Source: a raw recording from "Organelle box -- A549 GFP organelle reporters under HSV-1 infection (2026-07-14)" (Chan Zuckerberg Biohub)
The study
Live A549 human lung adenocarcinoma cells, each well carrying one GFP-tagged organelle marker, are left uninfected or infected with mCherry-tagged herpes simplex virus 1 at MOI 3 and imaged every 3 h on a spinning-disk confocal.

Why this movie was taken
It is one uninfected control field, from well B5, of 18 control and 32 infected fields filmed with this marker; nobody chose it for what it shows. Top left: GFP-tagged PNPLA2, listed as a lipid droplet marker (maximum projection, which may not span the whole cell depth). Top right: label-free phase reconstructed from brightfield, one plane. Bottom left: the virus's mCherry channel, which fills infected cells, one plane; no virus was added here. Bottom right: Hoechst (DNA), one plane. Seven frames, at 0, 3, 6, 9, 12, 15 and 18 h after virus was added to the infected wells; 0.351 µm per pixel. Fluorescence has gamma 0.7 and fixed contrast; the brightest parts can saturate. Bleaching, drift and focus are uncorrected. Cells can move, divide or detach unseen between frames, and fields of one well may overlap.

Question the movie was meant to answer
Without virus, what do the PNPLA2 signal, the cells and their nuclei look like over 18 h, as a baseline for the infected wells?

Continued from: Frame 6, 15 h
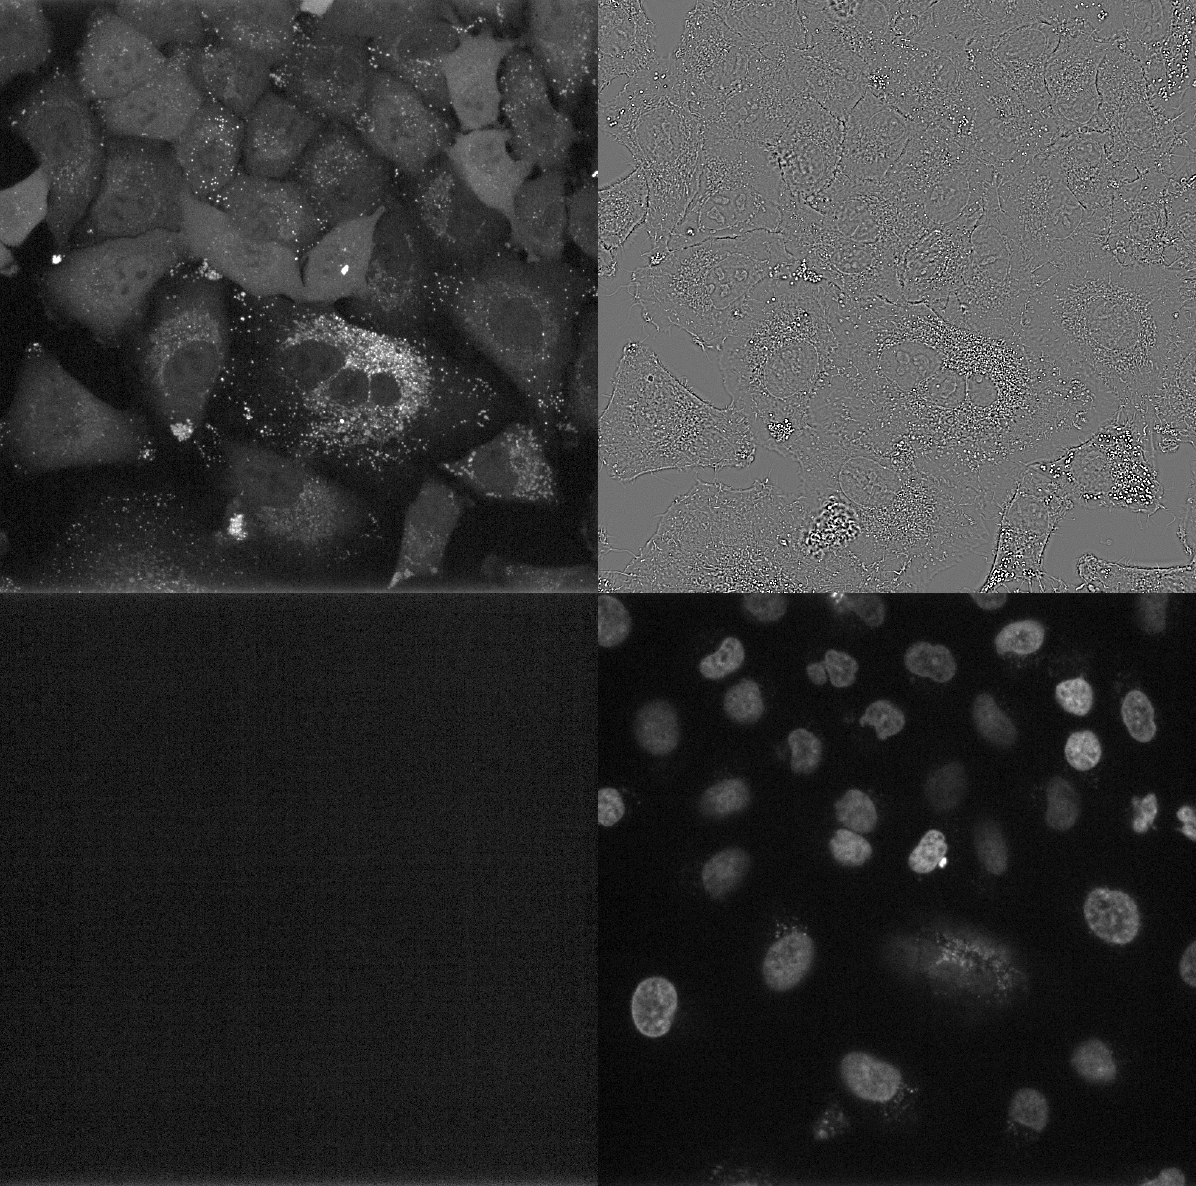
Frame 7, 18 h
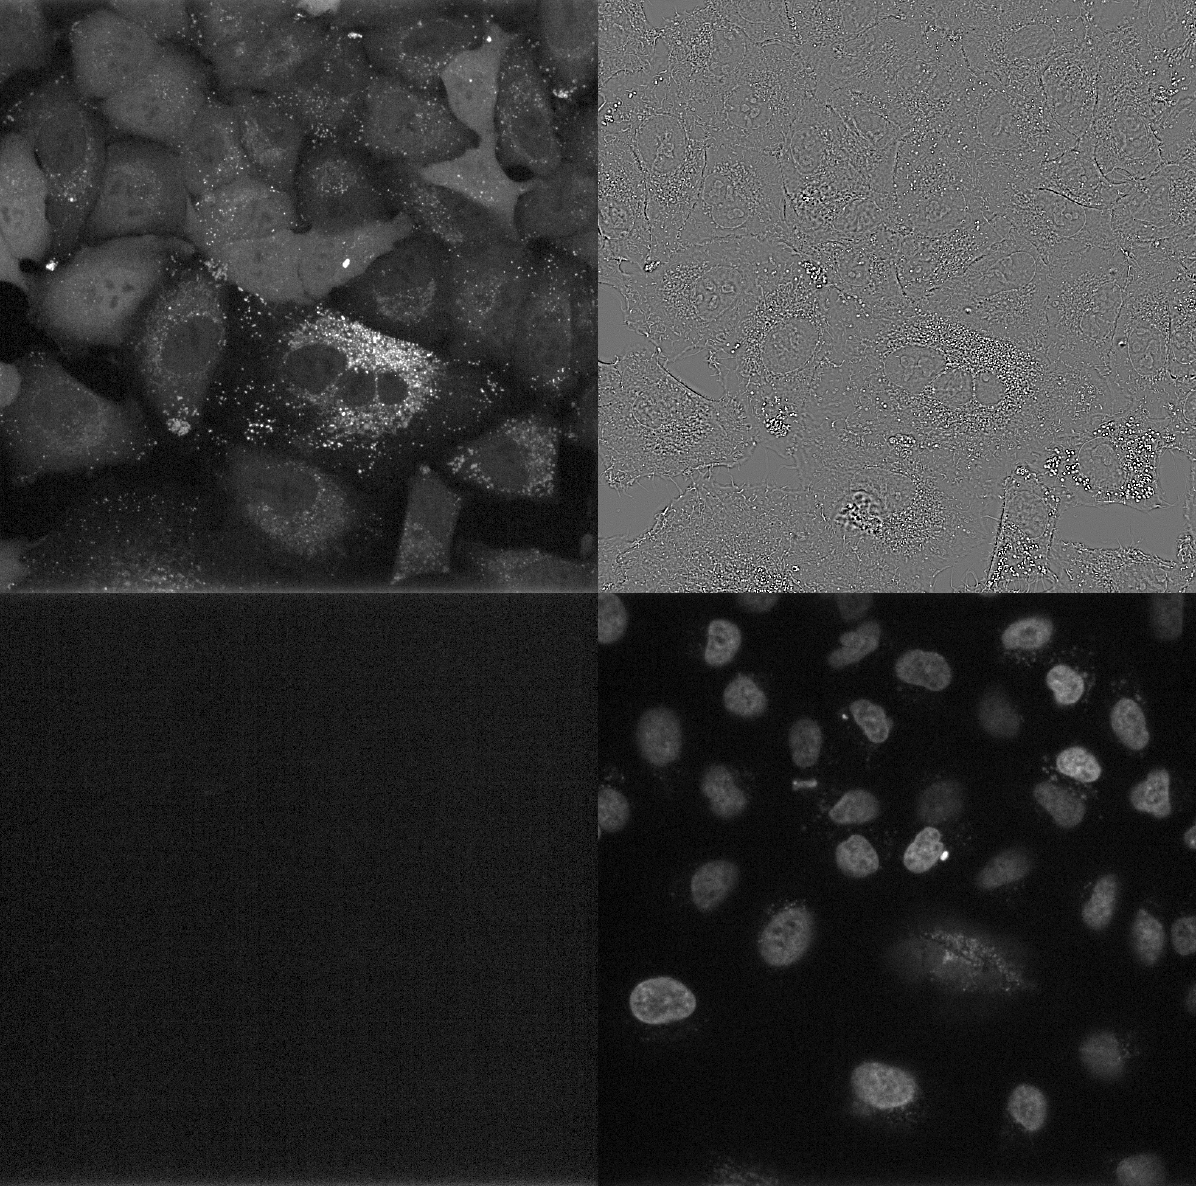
The uninfected population is still proliferating. The large-nucleus cell to the upper right of the giant has given way to two flattened cells with smaller nuclei about 21 µm apart, so it probably divided and respread between frames. The crumpled right-edge pair supports recent mitosis: its fully visible nucleus is now larger and smoother. Two bright sister cells higher up have moved apart yet keep matching diffuse PNPLA2, while below the giant one daughter stays puncta-rich and its sister puncta-poor, so lipase distribution persists within individual cells.

The suspected micronucleus now looks continuous with its nucleus, so it may have been a lobe. A new Hoechst bar, about 8 µm long, is probably debris: no rounded cell surrounds it, and a trace of mCherry-channel signal within 3 µm suggests autofluorescence. The vacuolated mass below the giant has shifted over a neighbour's nucleus and lost its bright PNPLA2 and Hoechst signals, suggesting degradation or a depth change.

The giant remains trinucleate and puncta-rich. Without infection, the baseline therefore includes division, irregular nuclei, debris and strongly heterogeneous PNPLA2, but no cell-filling mCherry.

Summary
These uninfected A549 cells keep a neutral-lipid lipase, PNPLA2, in two main places: a diffuse pool, and puncta that are probably lipid droplets, where it begins triglyceride breakdown. The marker shows the lipase's location, not its activity. From 0 to 6 h, subconfluent cells crawl, change shape and shift their puncta, with no mitosis visible.

Division becomes visible at 9 h, when the cell below the giant is in late anaphase or telophase and another, near the top, is probably in prometaphase. At 12 h another cell forms a metaphase plate, and one more is probably in prometaphase. By 15 h all have separated and respread, while other nuclei have probably divided between frames. Counting the giant once, nuclei rise from roughly 26 at 0 h to 37 at 18 h, although cells crossing the field's edges contribute, and the gaps narrow.

Neighbours differ in lipase pattern throughout. The trinucleate giant never divides and keeps dense puncta, which increasingly favour one side of its nuclei from 9 h. A few granular masses and compact Hoechst bodies suggest limited background death.

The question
The movie answers partly. Without virus, most cells stay attached, move and proliferate (0, 9, 15 and 18 h). PNPLA2 ranges from almost wholly diffuse to densely punctate, often with faint perinuclear rims, clearest at 6 and 9 h. Bright puncta fall by about 40%, from roughly 1,120 to 650, mostly before 9 h, while dim ones remain; one other control field in this well and one in another fall similarly, so infected wells need time-matched controls. Most nuclei are ovals, but lobed, notched and mitotic ones are normal here, so rounding, condensed chromatin or punctum redistribution alone would not indicate infection. No cell fills with mCherry; traces at the bright globule at 0–9 h and at debris warn of false positives. In one infected field checked for comparison, mCherry is visible by 6 h and later fills many cells, many of them rounded with Hoechst concentrated at the nuclear rim.

Two wells cannot give the full well-to-well range, puncta are not confirmed as droplets, and 3 h gaps, focus and bleaching limit quantitative comparison.

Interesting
1. The cell dividing at 9 h shows similar punctate PNPLA2 in both lobes, yet one daughter carries about twice its sister's punctate signal at 12 h and about three times at 15 and 18 h, while both keep crowded phase granules. Sisters may diverge in lipase docking after division rather than simply inheriting unequal loads. The difference is clear; its origin is uncertain, because a rounded cell is hard to measure in projection and the daughters differ in size. Test with minute-scale 3D imaging, a neutral-lipid dye and many sister pairs.

2. Bright puncta fade across the field from the first hours while the giant stays loaded. Recovery from plating or medium change, growth or crowding might consume droplets, and polyploidy might favour storage; polyaneuploid cancer cells have been reported to hold more droplets [PMC8478749]. Bleaching alone fits the giant poorly, but cell turnover and focus leave this tentative. Test with unexposed fields fixed at each time, neutral-lipid staining, density control and ATGL inhibition.

3. Some strongly diffuse cells carry signal in the nucleus, outlining dark nucleolus-like spots, visible in places from 0 h and clearest from 12 h, whereas the giant's nuclei largely exclude it. Free GFP cleaved from the fusion, or real nuclear PNPLA2, could explain this. I am moderately sure of the pattern, though projection adds overlying cytoplasm, and unsure of the cause. Test with optical sections, a GFP immunoblot and antibody staining of untagged PNPLA2.

